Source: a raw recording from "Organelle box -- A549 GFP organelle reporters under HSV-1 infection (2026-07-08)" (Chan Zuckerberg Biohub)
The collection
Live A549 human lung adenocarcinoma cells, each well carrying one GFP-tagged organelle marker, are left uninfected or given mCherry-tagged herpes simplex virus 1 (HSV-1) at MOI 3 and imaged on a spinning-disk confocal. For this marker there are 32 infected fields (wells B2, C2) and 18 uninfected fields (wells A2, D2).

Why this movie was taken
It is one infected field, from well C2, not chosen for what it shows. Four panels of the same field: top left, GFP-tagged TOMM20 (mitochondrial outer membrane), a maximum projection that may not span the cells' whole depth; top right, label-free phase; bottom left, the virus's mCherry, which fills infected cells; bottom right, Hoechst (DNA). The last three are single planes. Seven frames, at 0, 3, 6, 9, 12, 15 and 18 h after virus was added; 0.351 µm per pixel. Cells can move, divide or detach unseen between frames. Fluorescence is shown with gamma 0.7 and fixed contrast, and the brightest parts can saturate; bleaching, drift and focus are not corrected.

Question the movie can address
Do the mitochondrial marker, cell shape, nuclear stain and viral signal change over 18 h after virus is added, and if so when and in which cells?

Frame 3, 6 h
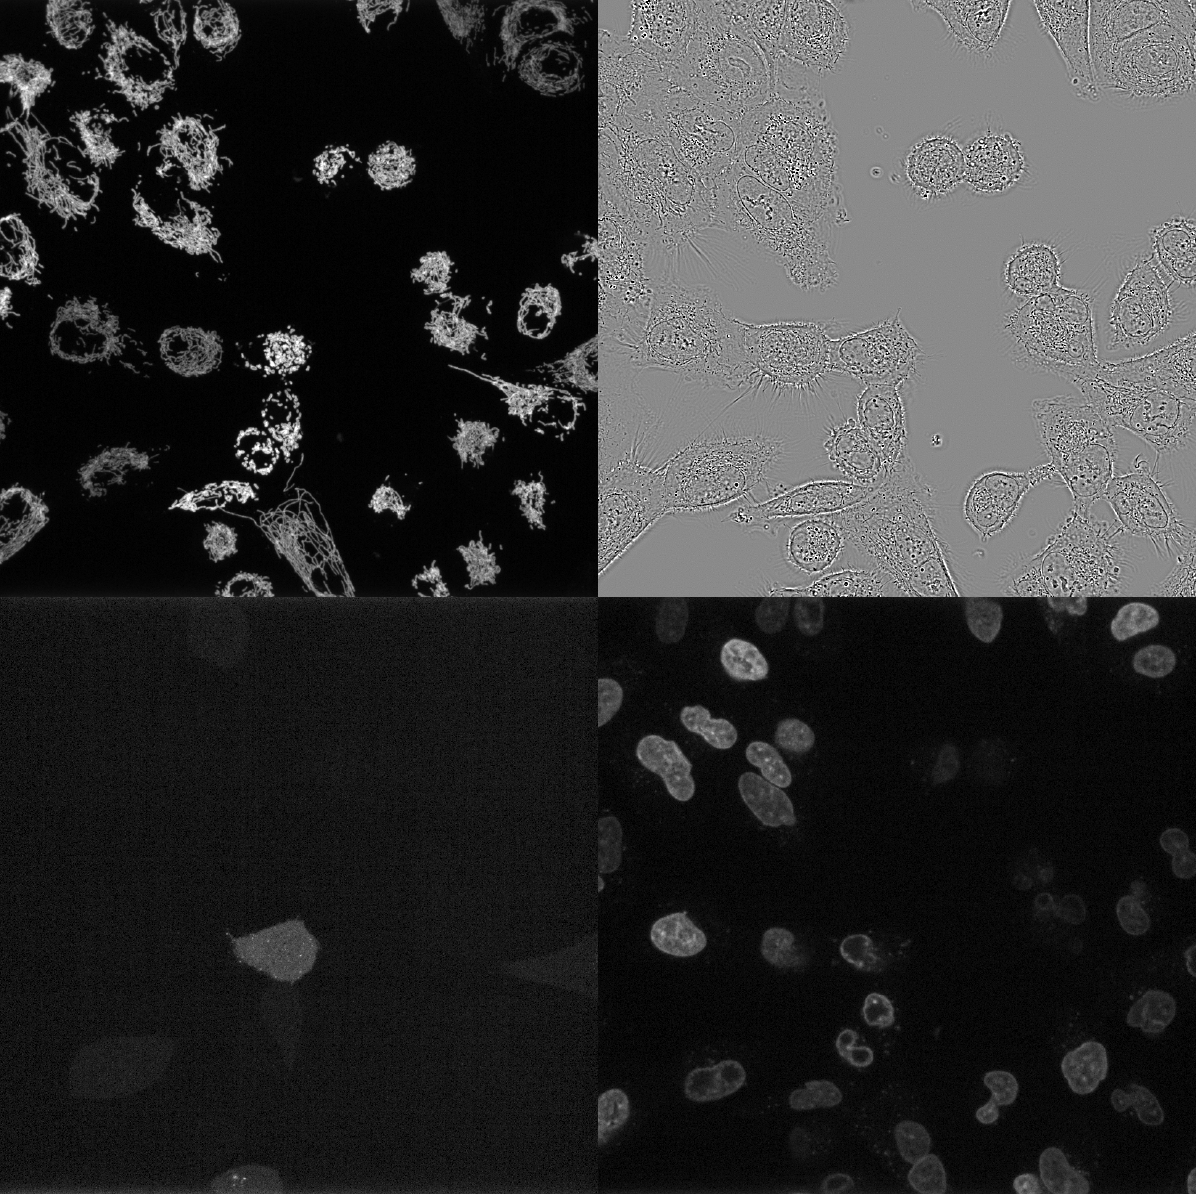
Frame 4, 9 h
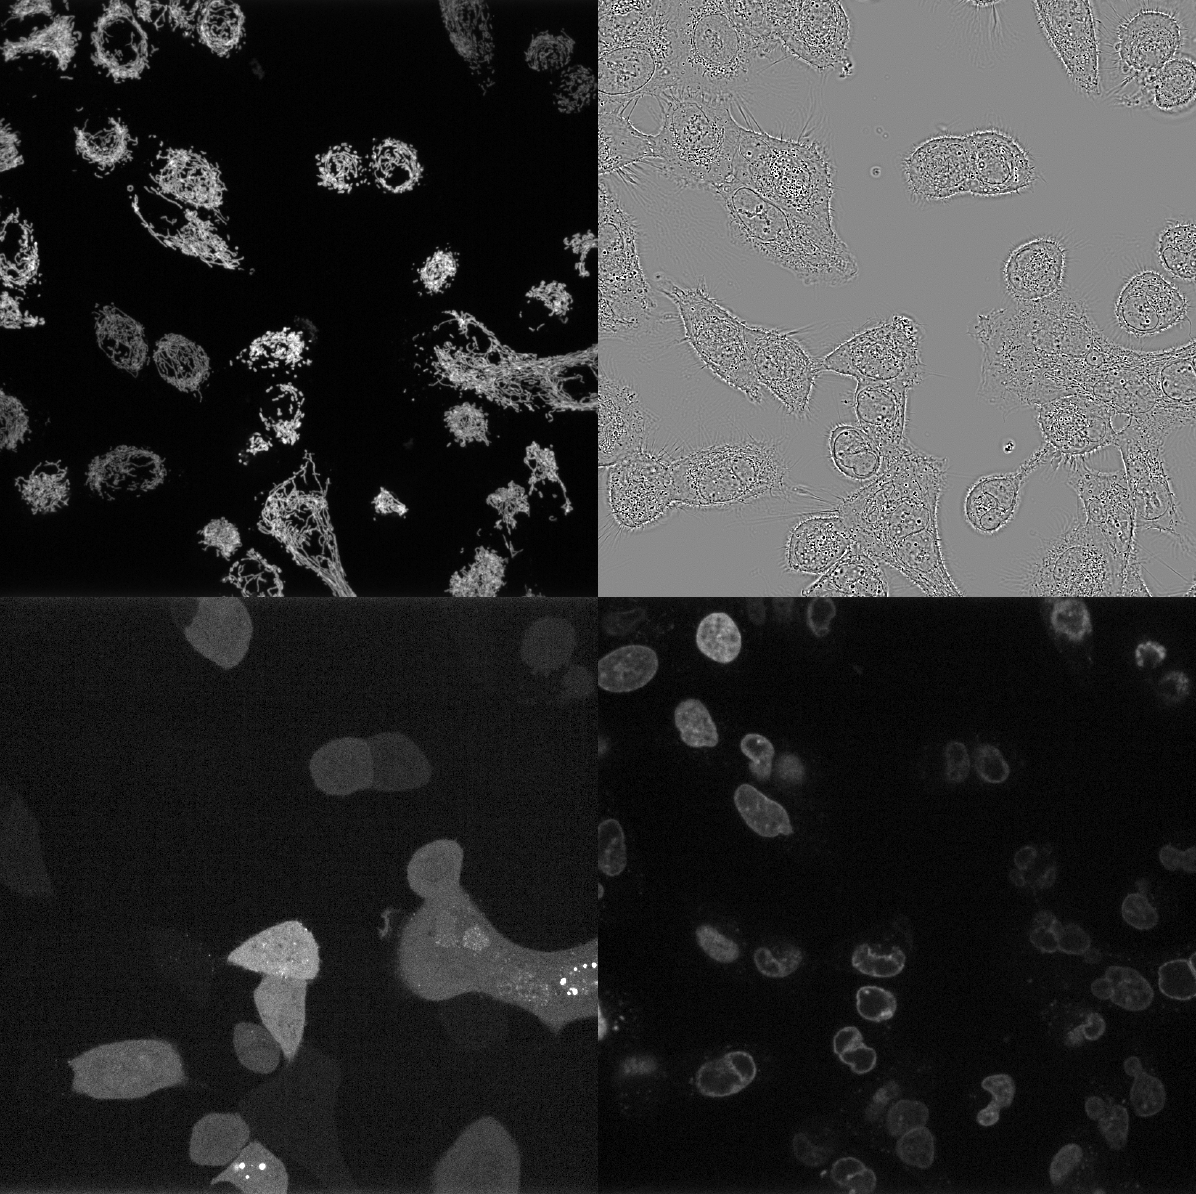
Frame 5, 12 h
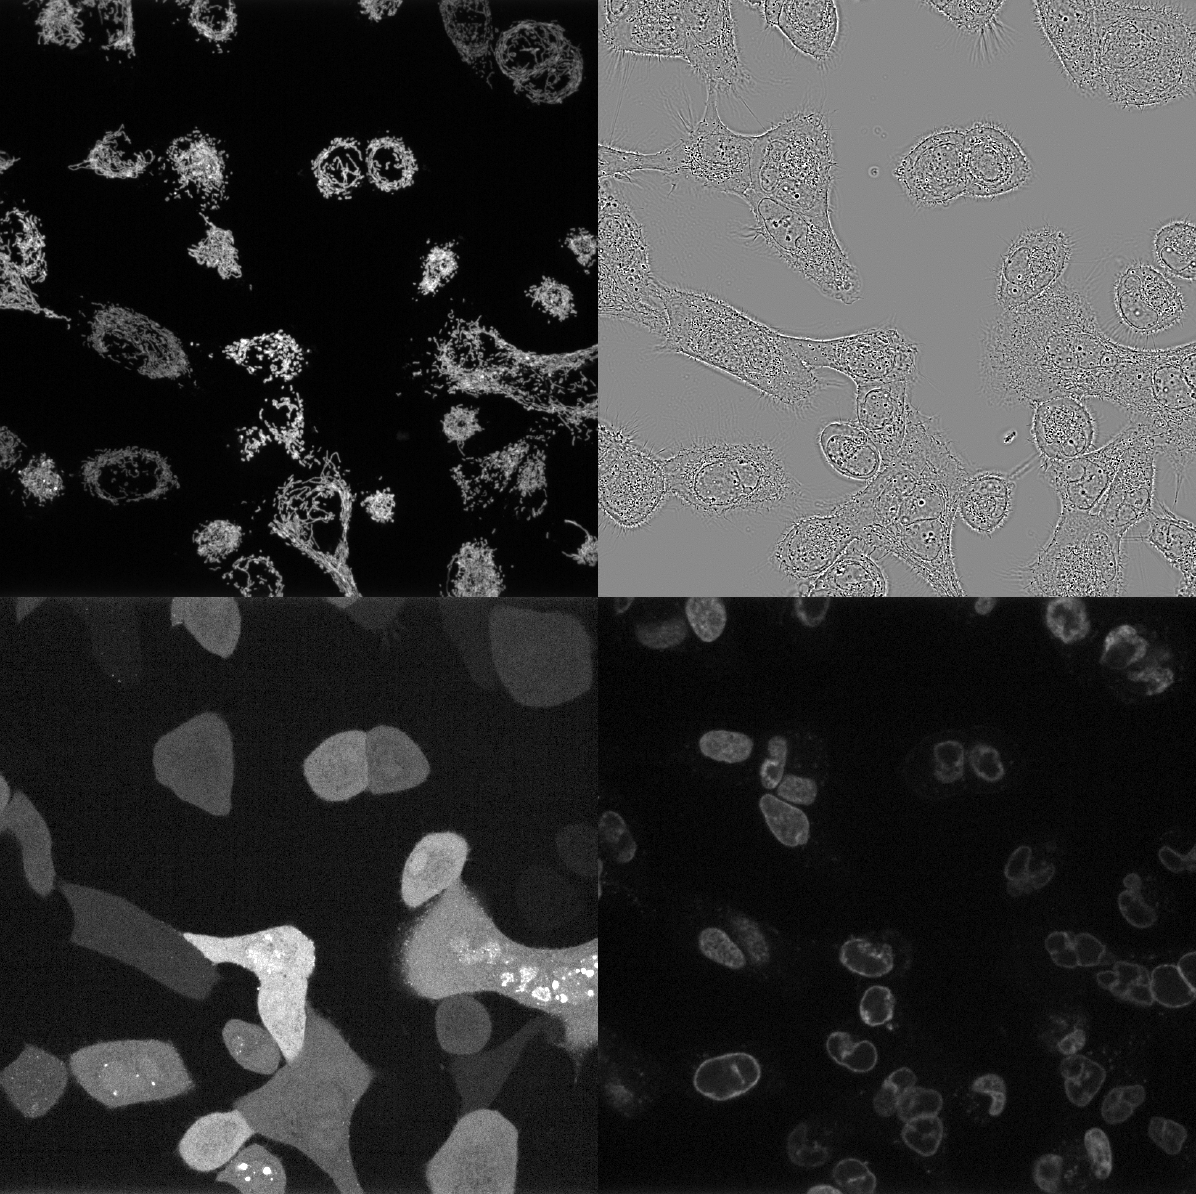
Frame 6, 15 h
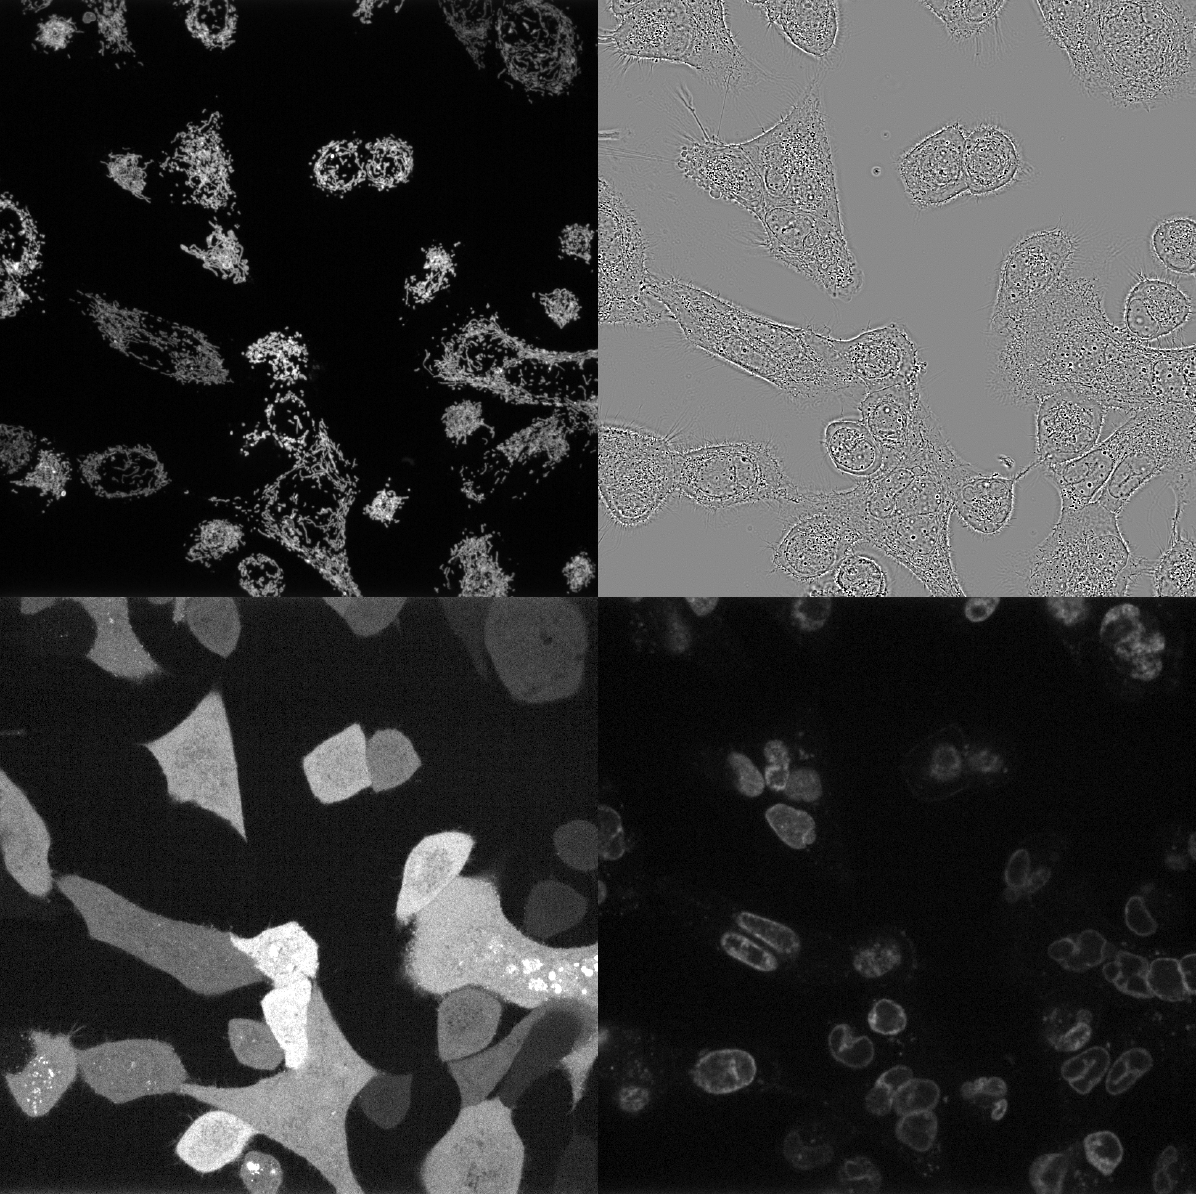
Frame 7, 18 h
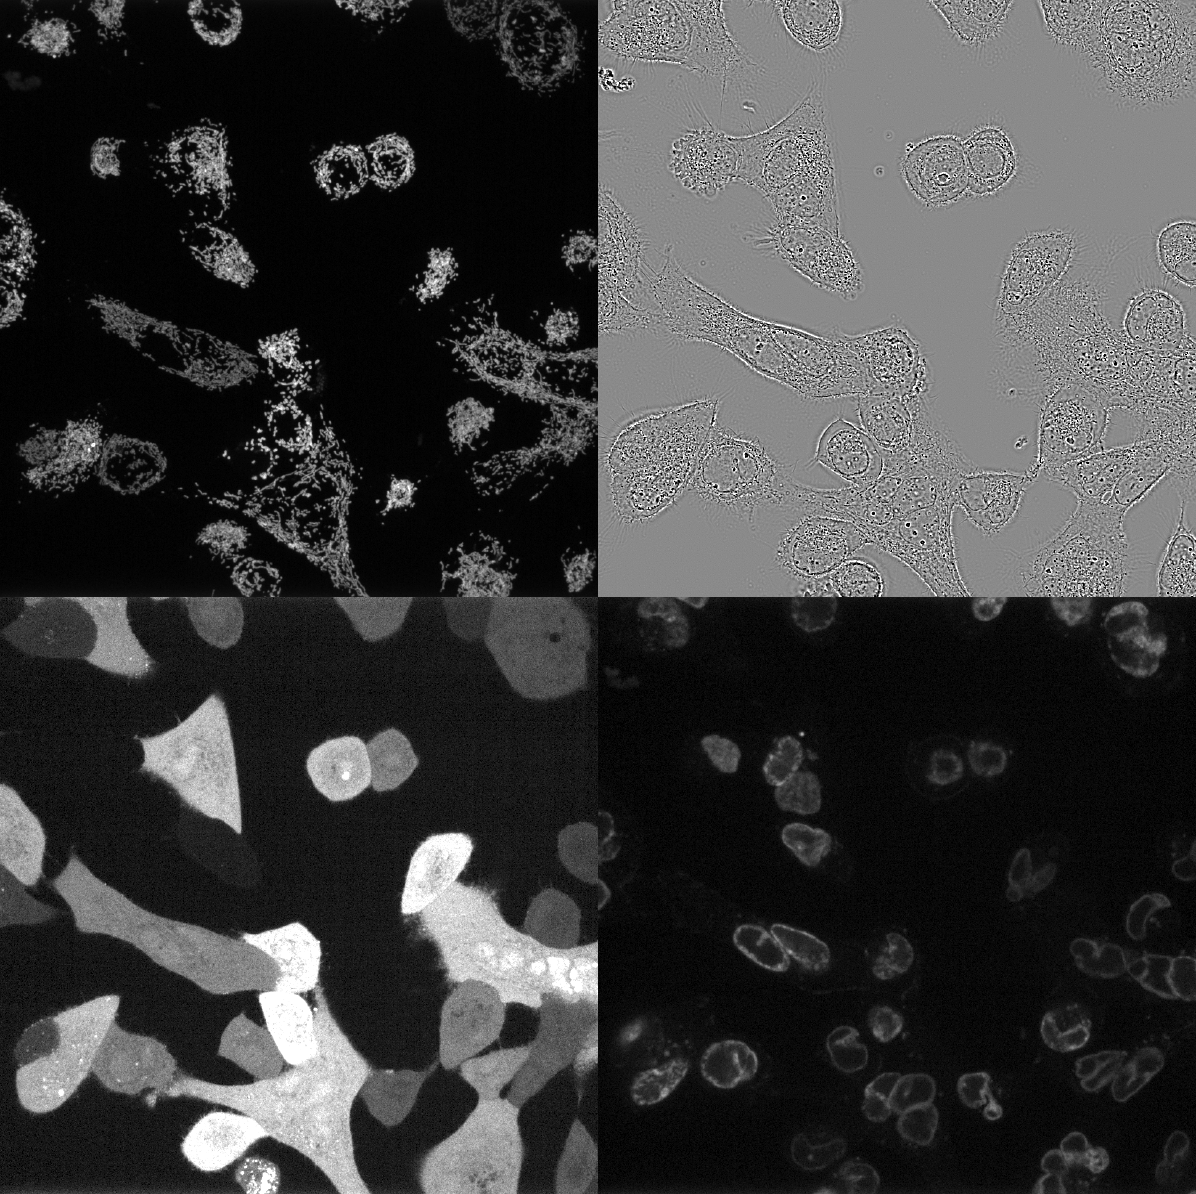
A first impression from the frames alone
Two infected neighbours appear to fuse into one body with pooled mitochondria. Up to 9 h these neighbours had separate mitochondrial networks and unequal mCherry. By 12 h they share one elongated body with even mCherry, pooled mitochondria and two adjacent nuclei, and this persists to 18 h. HSV-1 glycoproteins can fuse cells, but many strains do so sparingly, so the extent in A549 deserves measurement. Overlap or replacement of one cell within the three-hour gap is not excluded.

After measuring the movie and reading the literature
Herpes-infected lung cells fuse and share mitochondria
In a herpes simplex-infected culture, two neighbouring lung cells merge between 9 and 12 hours into one two-nucleus cell with a shared interior, and in another field green mitochondria spread from one cell into a merged neighbour that had none.

What is untested comes first. These movies have no membrane marker, no fusion-null virus and no cytoplasmic dye in uninfected cells, so the viral cause is inferred. Fusion itself is well supported for two pairs.

HSV-1-infected cells carry the glycoproteins the virus uses to enter cells, and can fuse with neighbours, though this is said to be rare (PMC5962101). In the main movie, cells A and B have separate nuclei and mitochondria to 9 h. At 9 h mCherry is near zero in A and 20-47 above background in B. By 12 h there is one body with two touching nuclei and one network. mCherry runs 230-278 along it at 12 h and 657-751 at 15 h, without a step, while the same measure finds a step of 823 to 525 in a bordered pair. Against this, a coarser profile shows a mid-body rise of about 15% at 12 h and a dip at 18 h, and one of eight sampled abutting pairs matched by mCherry alone.

One pair in C_2_3 is the sharper test. A GFP-positive cell met a GFP-negative one. At 9 h their mCherry was near-even (134-174), but GFP filament sums were 1714 and 28. They became 1054 and 441 at 12 h, then 708 and 716 at 15 h. Another GFP-negative neighbour stayed at 8-14. A single-frame projection could make overlapping cells look joined, and did so for that neighbour in mCherry at 15 h; it does not easily make a marker even out over two intervals. GFP also dims across the field, so not all of the donor's loss is sharing. In this pair the cytoplasm mixed first and mitochondria followed.

One further pair, in B_2_13, went from separate nuclei at 6 h to a shared body with flat mCherry at 9 h. Three more mergers are less certain. None was identified in B_2_7. In total that is three supported and three less certain events in four infected fields, from a non-exhaustive look. Many touching neighbours stay distinct.

No clear merger was seen in two uninfected movies, but one A_2_7 pair looks joined in GFP.

Nucleus A still looks filled at 12 h, when its cytoplasm carries mCherry, and ring-shaped at 15 h. Fusion may have delivered viral product first, or A may already have been infected.

HSV-1 syncytia are known and strain-dependent, and the strain here is not stated. What I did not find in print is the live order of cytoplasmic and mitochondrial mixing in HSV-1-fused A549 cells, seen here once.

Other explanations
1. One cell slides over or under the other (about 4%). For: 3 h gaps, GFP is a projection, and mCherry was misleading in one C_2_3 frame. Against: no double-intensity zone or step at 12 and 15 h, nuclei side by side in one plane. Does not explain GFP evening out in C_2_3.
2. Two separate cells that happen to match in mCherry (about 2%). For: 3.6% of random pairs agree within 10% and one sampled abutting pair matched. Against: match held over three frames, no phase border seen, continuous network.
3. One cell lost, the other binucleate or divided (about 1%). Against: both nuclei track with their own brightness; pair GFP did not drop sharply.
4. Pre-existing binucleate cell. Excluded for this pair, separate from 0 to 9 h; applies to the B_2_7 cell with two adjacent nuclei at 0 h.
5. Fusion unrelated to virus (about 15-20%, not exclusive of fusion). 0 clear cases in 2 uninfected movies, but one A_2_7 pair, separate at 6 h, looks joined later, and uninfected cells lack a cytoplasmic dye.
6. For C_2_3: the negative cell switches on its own TOMM20-GFP. Against: it was negative for 9 h, the control neighbour stayed negative, and the donor side lost what the other gained from 9 to 12 h. Low probability.

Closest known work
Nearest opened: PMC5962101 (passages). Says cell fusion rarely occurs in HSV-1 infections; wild-type virus forms syncytia with salubrinal, and mutations in four viral genes can cause fusion; scored by ZO-1 and nuclei at 12-18 h in Vero cells. Same: syncytia in this time window. Differs: fixed cells, drug or mutant, no organelle marker. Left as new: a live record in A549 of one pair in which cytoplasmic reporter is shared before mitochondria.

Others:
- PMC10675736 (opened, passages): isolates HB94 and HN19 differ strongly in syncytium formation, the weaker still showing a small amount. A549 cells are listed, but the syncytial assay read uses fixed Vero cells at 24 h.
- PMC13556964 (opened, passages): review of syncytial HSV-1, including fusion with uninfected neighbours; no mitochondrial mixing in the passages read.
- PMC3131258 (opened, passages): fusogenic HF-derived viruses in oral cancer cells; no A549 match.
- PMC3698045 (keyword search of the paper): HSV-1 in A549 and Vero; no match for syncytia, multinucleation or fusion.
- PMC6832731 (abstract only): stepwise chromatin marginalisation in HSV-1 infection, consistent with the ring-shaped nuclei.
- PMC11166935 (abstract only): organelle dynamics through syncytia formation in SARS-CoV-2.

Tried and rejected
- Automated nuclear rim/centre ratios: failed on touching nuclei.
- Automated outline of the 12 h body merged with a neighbour; not used.
- First GFP-transfer script crashed; corrected in a check.
- GFP disc means in C_2_3: the formerly positive side reads 114 at 0 h and 100 at 18 h, because mitochondria sat beside the nucleus; replaced by half-body filament sums.
- Main 18 h axis bins left the body; not used.
- B_2_7 two-nucleus cell: already so at 0 h, not counted.
- GFP and nuclear closeness in uninfected wells: not specific.
- No fusion rate: 4 of 32 infected and 2 of 18 uninfected fields seen, contacts not counted exhaustively.

